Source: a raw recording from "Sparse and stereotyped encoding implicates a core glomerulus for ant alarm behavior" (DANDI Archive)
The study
The authors image odour-evoked calcium in the antennal lobe, the brain's first smell centre, of living clonal raider ants (Ooceraea biroi), asking how alarm pheromones are represented across its glomeruli and how alike this is between individuals. The collection covers alarm pheromones, general odorants and a paraffin oil control.

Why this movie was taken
It is one recording of many, a general odorant trial in an adult worker (97-104 days) from the unilateral alarm pheromone imaging group. Undiluted isopropanol is given from 2.3 to 7.3 s. Olfactory sensory neurons express GCaMP6s (ObirOrco-QF2, 15xQUAS-GCaMP6s), brighter when calcium rises; their axons end in the glomeruli. Two-photon, right antennal lobe; up is lateral, right is anterior, though the picture may be rotated or mirrored. Left: fluorescence, dim planes brightened up to 5-fold. Right: largest dF/F among the planes against the first two volumes, black 0% or less, white +150%; falls are not shown. Each frame is a maximum projection of 8 of 33 planes, 15 µm apart (35-140 µm deep), so depths overlap. 40 volumes, about 1.2 s apart, 0-47.18 s; pixels 0.385 µm. Sideways shifts were cancelled; depth drift and bleaching were not, and movement can cause speckle, patches or bright edges on the right.

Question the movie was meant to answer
Does calcium in the antennal lobe change with isopropanol, and if so where, when and for how long?

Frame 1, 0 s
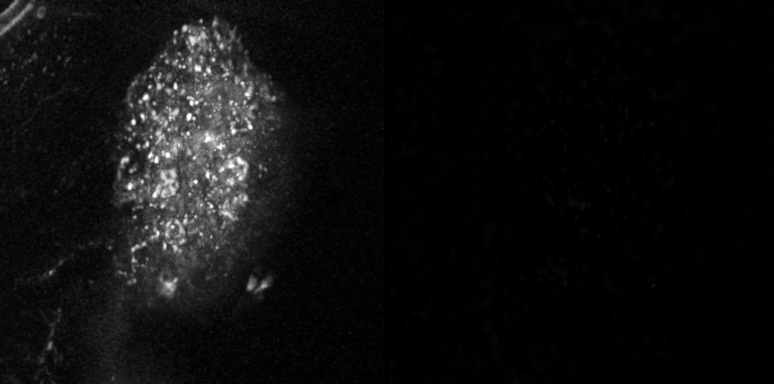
The antennal lobe receives the axons of olfactory sensory neurons from the antenna, which sort into glomeruli, small knots of synapses. In insects generally, each neuron mostly expresses one odorant receptor alongside the co-receptor Orco, and neurons sharing a receptor converge on the same glomerulus, so an odour becomes a spatial pattern of active glomeruli. Clonal raider ants have about 500 of them. When odour opens the receptor channels, the neurons depolarise and spike, calcium enters their axon terminals and triggers transmitter release, and GCaMP6s there brightens. The movie therefore reports sensory input to the lobe, not the output of its projection neurons.

Isopropanol, a small volatile alcohol, will test which of these inputs it recruits and how quickly they recover.

The lobe is now at rest, 2.3 s before odour. Resting GCaMP6s already outlines the sensory arbor as dense bright puncta and several ring-like clusters, probably terminals around individual glomerular rims, though overlapping depths prevent clean separation. That brightness mixes indicator level, axon density and resting calcium, so it does not mark activity. The dF/F map is almost empty, as it must be for a volume that helps define its own baseline; only faint specks remain, consistent with noise.

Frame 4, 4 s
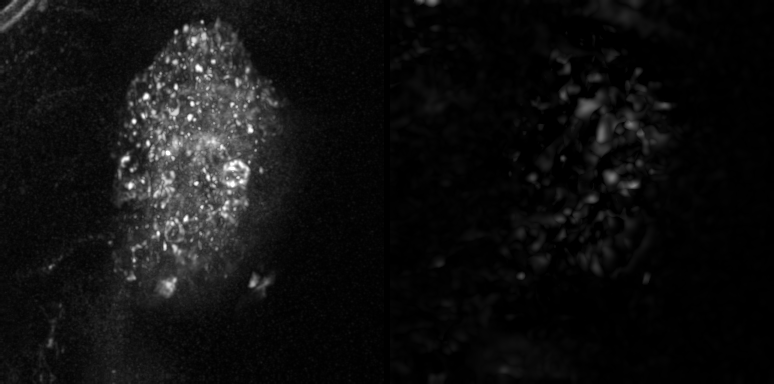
The lobe has moved within the imaged depths about a second after isopropanol began, so any first sensory response is mixed with displacement. The evidence is that its anatomy changed: one glomerulus-like cluster closed from a partial to a complete bright ring, a neighbouring cluster across the lobe faded, and many puncta vanished while others appeared. The paired bright structure beyond the lobe also changed shape, and dF/F rose at the tissue edge outside it. Calcium entry alone would brighten terminals in place. A depth shift, perhaps from the ant moving its muscles or pumping haemolymph, better explains gains and losses together.

Before this, dF/F was nearly empty, with two weak patches around odour onset. Now moderate patches scatter across the lobe, the largest in its middle and beside the ring. Some may be sensory terminals answering the alcohol, since GCaMP6s can rise within a second, but that is a guess. Patches that stay while the anatomy settles back would support true input.

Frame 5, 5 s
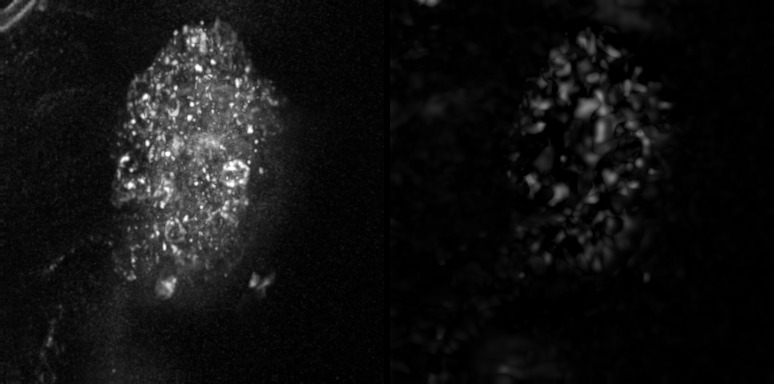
Isopropanol is probably now driving sensory neurons that end in the part of the lobe farthest from the paired bright structure, its lateral end, on top of the displacement. Several compact patches there and along the flank opposite the ring, close to empty a second ago, have reached about 25-35% dF/F in one volume. The lobe made its main shift in the step before, when these same places hardly rose. In this step the outlines around them changed less, while the terminals inside them brightened. A rise that lags the shift fits calcium entering a few glomeruli as the alcohol reaches the antenna and opens receptor channels, although the lobe has not stopped moving entirely and residual displacement could add to it.

The two large central patches, already present in the step that displaced the lobe, have strengthened by roughly a quarter to a half, while the one beside the ring holds. Their growth would also fit sustained calcium entry while receptors stay occupied, but because they appeared together with the shift, a held displacement could do the same. The ring itself stays closed. Decay of any of these patches after odour ends at 7.3 s, without a matching anatomical return, would favour odour input.

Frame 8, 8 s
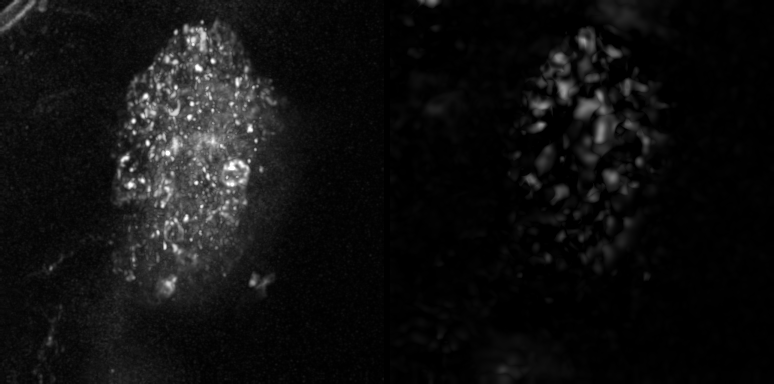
Sensory input to the lateral end of the lobe has built up through the isopropanol pulse and has begun to ease about a second after it ended. The compact patches there climbed to their strongest, about 30-45% dF/F, at 7.3 s, the moment the odour stopped, and are now slightly weaker. The lobe's anatomy stayed nearly still throughout, so this growth and first decline are hard to blame on movement. They suit glomeruli whose terminals keep accumulating calcium while receptors are occupied, read through slow GCaMP6s, with alcohol still clearing from the antenna.

The two large central patches and the one beside the ring remain where they were and are less decisive. The elongated central patch strengthened by about 7 s and has mostly held, yet the lobe has not returned to its resting arrangement, so a held displacement may supply much of that signal. The smooth, faint patch across the lobe from the ring has also grown gradually and is still rising. Small fragments near the paired bright structure have weakened slightly.

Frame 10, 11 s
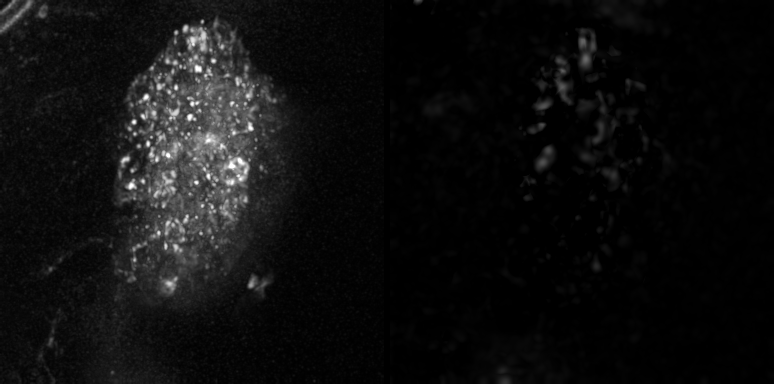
The lobe has shifted in depth again, partly back toward its resting position, and this separates two kinds of apparent sensory response. The central and ring-side patches lost about two-thirds of their dF/F within one volume, in the same step that the ring lost its clean outline, terminals between it and the opposite flank brightened, and the loop nearer the paired bright structure broke up. So abrupt and shared a loss suggests that displacement made much of those rises, which weakens the elongated central patch as a sign of input.

The patches at the lateral end behave differently. They had already lost about a fifth of their strength by 10 s, before the shift, and most remain visible after it at roughly half their peak. That looks more like calcium being cleared from active terminals after the odour, with the shift taking some signal too.

The smooth patch across the lobe from the ring has instead held or slightly strengthened, nearly 4 s after isopropanol ended. It could hold lingering calcium in one glomerulus, though incomplete realignment could also explain it.

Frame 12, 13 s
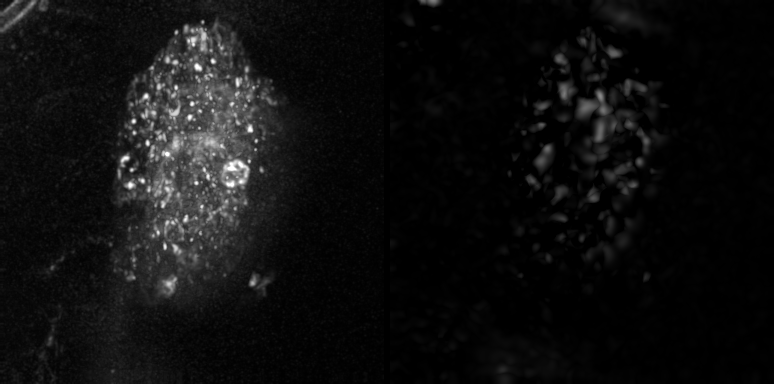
The lobe has been displaced in depth a second time, and only part of the apparent sensory response has returned with it, nearly 6 s after isopropanol ended. The bright ring closed into a clean outline again while terminals between it and the opposite flank dimmed, much as in the first shift. The central and ring-side patches rose with that step, more than doubling within one volume by 13 s, and fragments then spread across most of the lobe. That order suggests the lobe tilted or moved unevenly, probably from the ant's own movement. A late burst of sensory firing would not rearrange the anatomy.

The patches at the lateral end did not join this return. Overall they kept declining slowly, to about a third of their peak, although the lobe is displaced about as far from rest as during the odour. This is the best evidence so far that those terminals held odour-evoked calcium, while the central patches, which fade and return with position, are poor evidence.

The smooth patch across the lobe from the ring strengthened slightly through both shifts. Its lack of decay so long after odour could mean prolonged calcium in one glomerulus or a lasting local misalignment.

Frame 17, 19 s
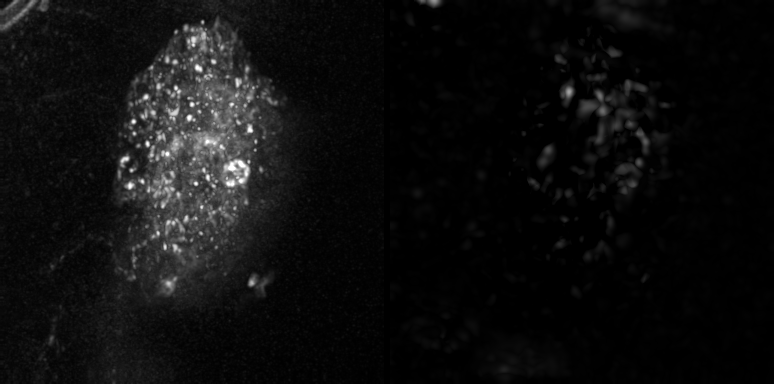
Odour-evoked input at the lateral end of the lobe has now almost cleared. Its patches faded smoothly from 13 s to near zero by 19 s, while the lobe held its displaced position and central fragments persisted. The whole decline since the end of isopropanol follows a time constant of about 5 s, probably slower than GCaMP6s unbinding alone, so alcohol leaving the antenna or firing that tails off gradually may prolong it.

One compact spot in the same half behaves differently. It was moderately raised at 13 s, more than doubled within one volume to about 110% dF/F, then fell to about 70% by 19 s while its neighbours changed little. A fast rise and slower decay in place would fit a burst of firing into one small glomerulus, probably spontaneous so long after the odour. However, the spot had also sunk and returned with the earlier shifts, so a bright terminal sliding into the imaged planes could look similar.

Elsewhere dF/F fell gradually, with many fragments in the half nearer the paired structure gone by 17 s. The central patches and the smooth patch across from the ring weakened more modestly. By 18 s the ring showed a renewed faint rise, from late calcium entry or continued realignment.

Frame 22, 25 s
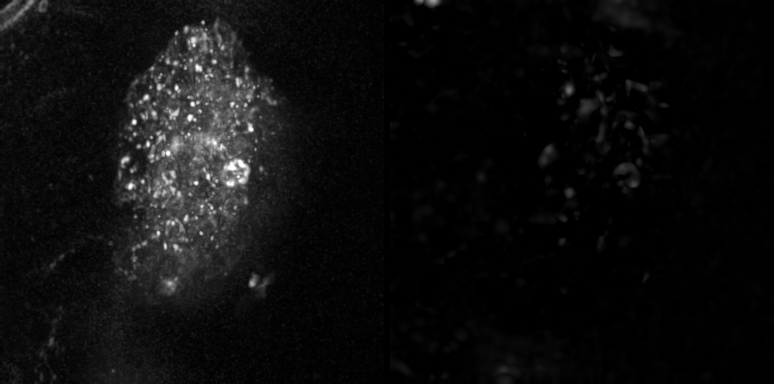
The lobe is still settling, and the patches that followed its displacement are fading with no sign of fresh odour input. The lateral-end patches that rose during isopropanol stay near zero. Elsewhere dF/F held until about 23 s, then dropped across the central patches, the ring side and many small fragments over the next two volumes. Most puncta and cluster outlines stayed in place, so this is probably slow realignment, with bleaching possibly adding to the loss.

The smooth patch across the lobe from the ring lost about a third of its strength, in step with the others. Nearly 18 s after isopropanol ended, that is too long for GCaMP6s decay alone, so I now doubt it as lingering odour-evoked calcium unless its neurons kept firing. The compact far-half spot brightened slightly again at 21 s and remains raised, which does not suit a single brief burst.

The ring's faint rise lasted until about 23 s and then weakened, yet it outlasts many fragments. Its bright rim has also thickened and become less even, so displacement explains it at least as well as late calcium entry.

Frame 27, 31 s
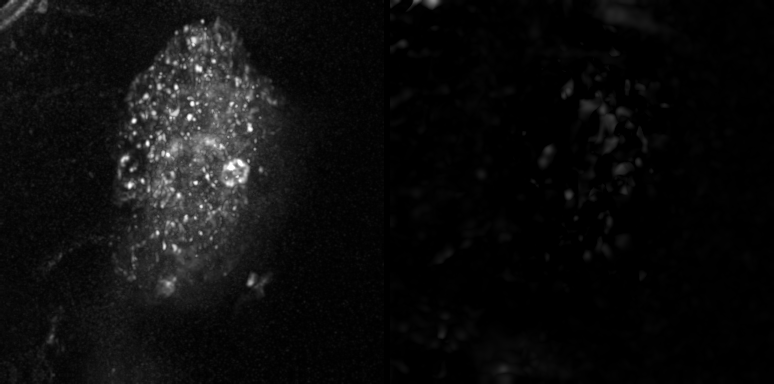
The lobe probably made a third displacement, and the apparent sensory input rose and fell with it more than 20 s after isopropanol ended. dF/F stayed low until 27 s, then about doubled within one volume in the central patches, along the flank on the ring's side and in fragments toward the paired bright structure. It eased after about 29 s and was back to its earlier level by 31 s. The cluster across the lobe from the ring dimmed and its small rings became less distinct in the same step, while most puncta stayed put, which fits a shift or tilt better than fresh sensory firing, though a shared spontaneous burst cannot be excluded.

The lateral-end patches that rose during isopropanol stayed almost dark, although the lobe was displaced as far from rest as before. Displacement alone therefore does not recreate them, which strengthens the reading of odour-evoked calcium there.

The compact far-half spot rose and fell with the shared patches, so a brief burst there now looks doubtful. The smooth patch across from the ring did not join the surge and remains weakly raised, so it behaves independently but still lacks odour timing. The ring's own rise has weakened.

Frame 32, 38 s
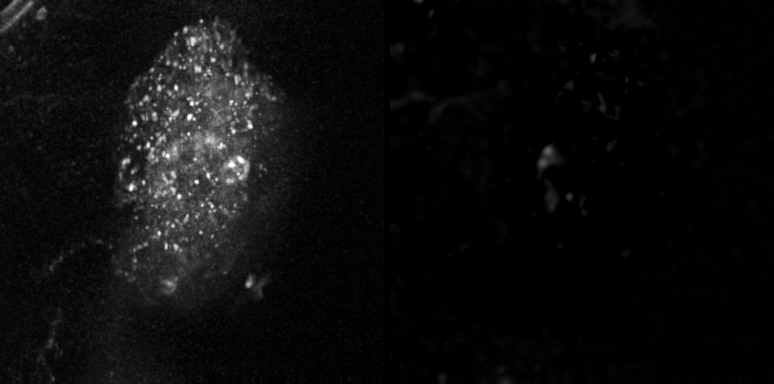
The lobe has drifted partly back toward its resting arrangement and is losing its broad apparent sensory response, while the smooth patch across from the ring moves the opposite way. The central and ring-side fragments had mostly faded by 34 s and, apart from a one-volume flare at 35 s, stayed low. That flare, which included the ring, came and went too quickly to suit GCaMP6s clearance and was probably a twitch.

The smooth patch instead roughly doubled its dF/F and enlarged over several volumes, and by 36-38 s a weaker neighbour had risen beside it, toward the paired structure. This supports its independence from the shared fragments. Slow spontaneous calcium entry into one or two glomeruli is possible. However, the cluster beside it has regained much of its resting outline, a faint branching structure outside the lobe also rose in dF/F, and an arc of puncta near the paired structure became clearer. Slow drift or tilt could therefore explain the pair at least as well. Growing some 30 s after isopropanol ended, the rise is unlikely to be a direct odour response.

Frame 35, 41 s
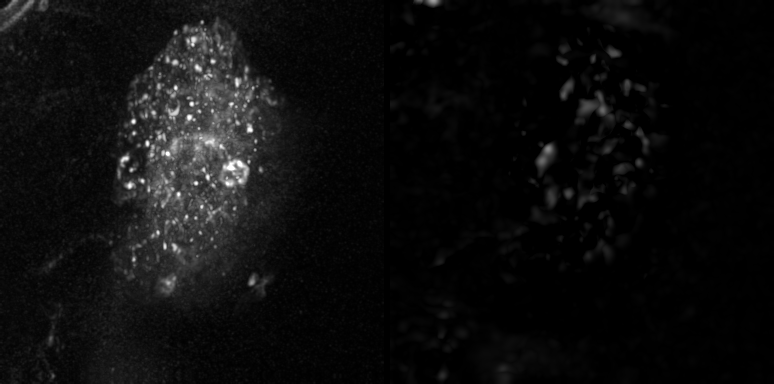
The lobe has probably made another displacement, and scattered apparent sensory input has returned with it, more than 30 s after isopropanol ended. dF/F stayed sparse at 39 s, rose at the ring and a few fragments beside it at 40 s, then broke out within one volume along the whole ring-side half, including the central region. In the same steps the ring became rounder, a small ring-like cluster sharpened in the far half, and the arc of puncta near the paired structure lost definition. dF/F also rose at the tissue edge outside the lobe. A tilt explains this one-sided outbreak better than sensory firing, although a spontaneous burst could contribute. The lateral-end patches that answered during isopropanol again stayed nearly dark.

The smooth patch narrowed by 40 s yet strengthened by about half between 39 and 41 s, and its neighbour persisted. The branching structure outside the lobe faded meanwhile, which weakens my suggestion that one shared drift raised both. Spontaneous calcium in one or two glomeruli remains possible, but a change of strength and outline during the shift shows that position still shapes this signal.

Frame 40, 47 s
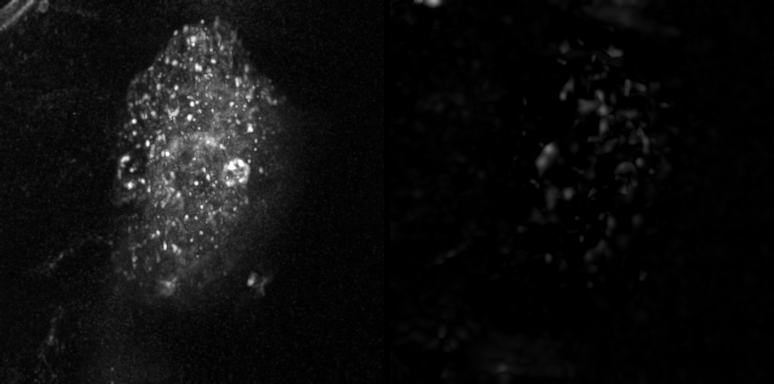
The lobe holds its displaced position to the end of the recording, and its apparent sensory input fades only slightly, with no new organised response. The central and ring-side fragments dip, flare at 45 s and weaken again by 47 s, while most puncta stay put. That flicker is too brief for GCaMP6s clearance and fits small residual movements. The ring is now rounder and its dF/F rise traces an arc along its rim, as expected if the rim had shifted, though calcium entry into its terminals could add to it.

The smooth patch across from the ring reached its highest value, about 60% dF/F, at 42 s and eased to about 45% by 47 s, some 40 s after isopropanol ended. Slow spontaneous input or a lasting misalignment remains possible, but an odour response does not fit.

Over the whole trial, the clearest odour-timed signal is a group of patches toward the lateral end of the lobe. They rose during isopropanol, were strongest as it ended, and decayed over the next 12 s without returning in later displacements. They probably report calcium in a few glomeruli. Central and ring-side rises mix movement with any response, and a decrease in calcium or activity in planes not shown cannot be excluded.

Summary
Olfactory sensory neurons carry odour signals from the antenna to glomeruli, where spikes open calcium channels in their terminals and GCaMP6s brightens. This reports sensory input to the lobe, not its projection-neuron output. At 0 s the resting terminals formed dense puncta and ring-like clusters. By 4 s, soon after isopropanol began, the lobe had shifted in depth: one cluster closed into a complete ring, other puncta vanished, and dF/F rises appeared in the middle and beside the ring. One volume later, at 5 s, compact patches rose toward the lateral end. They peaked at 7.3 s as the odour ended, faded with a time constant of about 5 s and were almost gone by 19 s. The central and ring-side rises instead collapsed near 11 s as the lobe moved back, and returned with displacement at 13, 28 and 41 s. A smooth patch across from the ring followed neither pattern: it grew until about 12 s, weakened, rose again after 31 s and peaked at 42 s. Two processes are therefore mixed, a probable odour response and the ant's own movement.

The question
Yes, probably: calcium rises toward the lateral end of the lobe within about 2.5 s of isopropanol onset, reaches roughly 30-45% dF/F in several compact patches, and decays over about 12 s after the pulse. Later displacements that changed the anatomy as much did not bring these patches back, although nearly a third of the area active during odour behaved this way and almost none showed the reverse. Trials of two other ants given isopropanol showed broad rises starting at the same time, with strong patches at the lateral end that also decayed by about 20-23 s, whereas two pheromone trials of this ant showed far less activity during the pulse. Broad responses to concentrated isopropanol are known in young clonal raider ants, though much weaker ones were found in older workers (PMC11265976). The central and ring-side rises cannot be divided between odour and movement. Patch counts are not glomerulus counts, since depths overlap, and decreases or activity in planes not shown remain possible.

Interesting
First, the lateral-end response outlasts the odour with a time constant of about 5 s, probably longer than GCaMP6s unbinding alone. Alcohol clearing slowly from the antenna or prolonged firing could explain it. Confidence is moderate for the timing, low for the cause. Recording antennal spikes with a measured odour pulse would test it.

Second, the first large shift followed isopropanol onset by about a second. Tissue outside the lobe also changed at that moment in two other ants given isopropanol, and less in this ant's pheromone trials, so the ants may react to the alcohol. Confidence is low, because later shifts came without odour. Filming antennae and muscles across repeated isopropanol and paraffin oil trials would show whether movement is locked to odour.

Third, the smooth patch strengthened late, and the corresponding place in two pheromone trials of this ant also rose late, after about 25 s. That argues against a late isopropanol effect and suggests slow drift of the lobe or recurring spontaneous activity. Confidence is moderate that it is not odour-driven, low for the cause. A calcium-insensitive red marker and odour-free trials would test this.

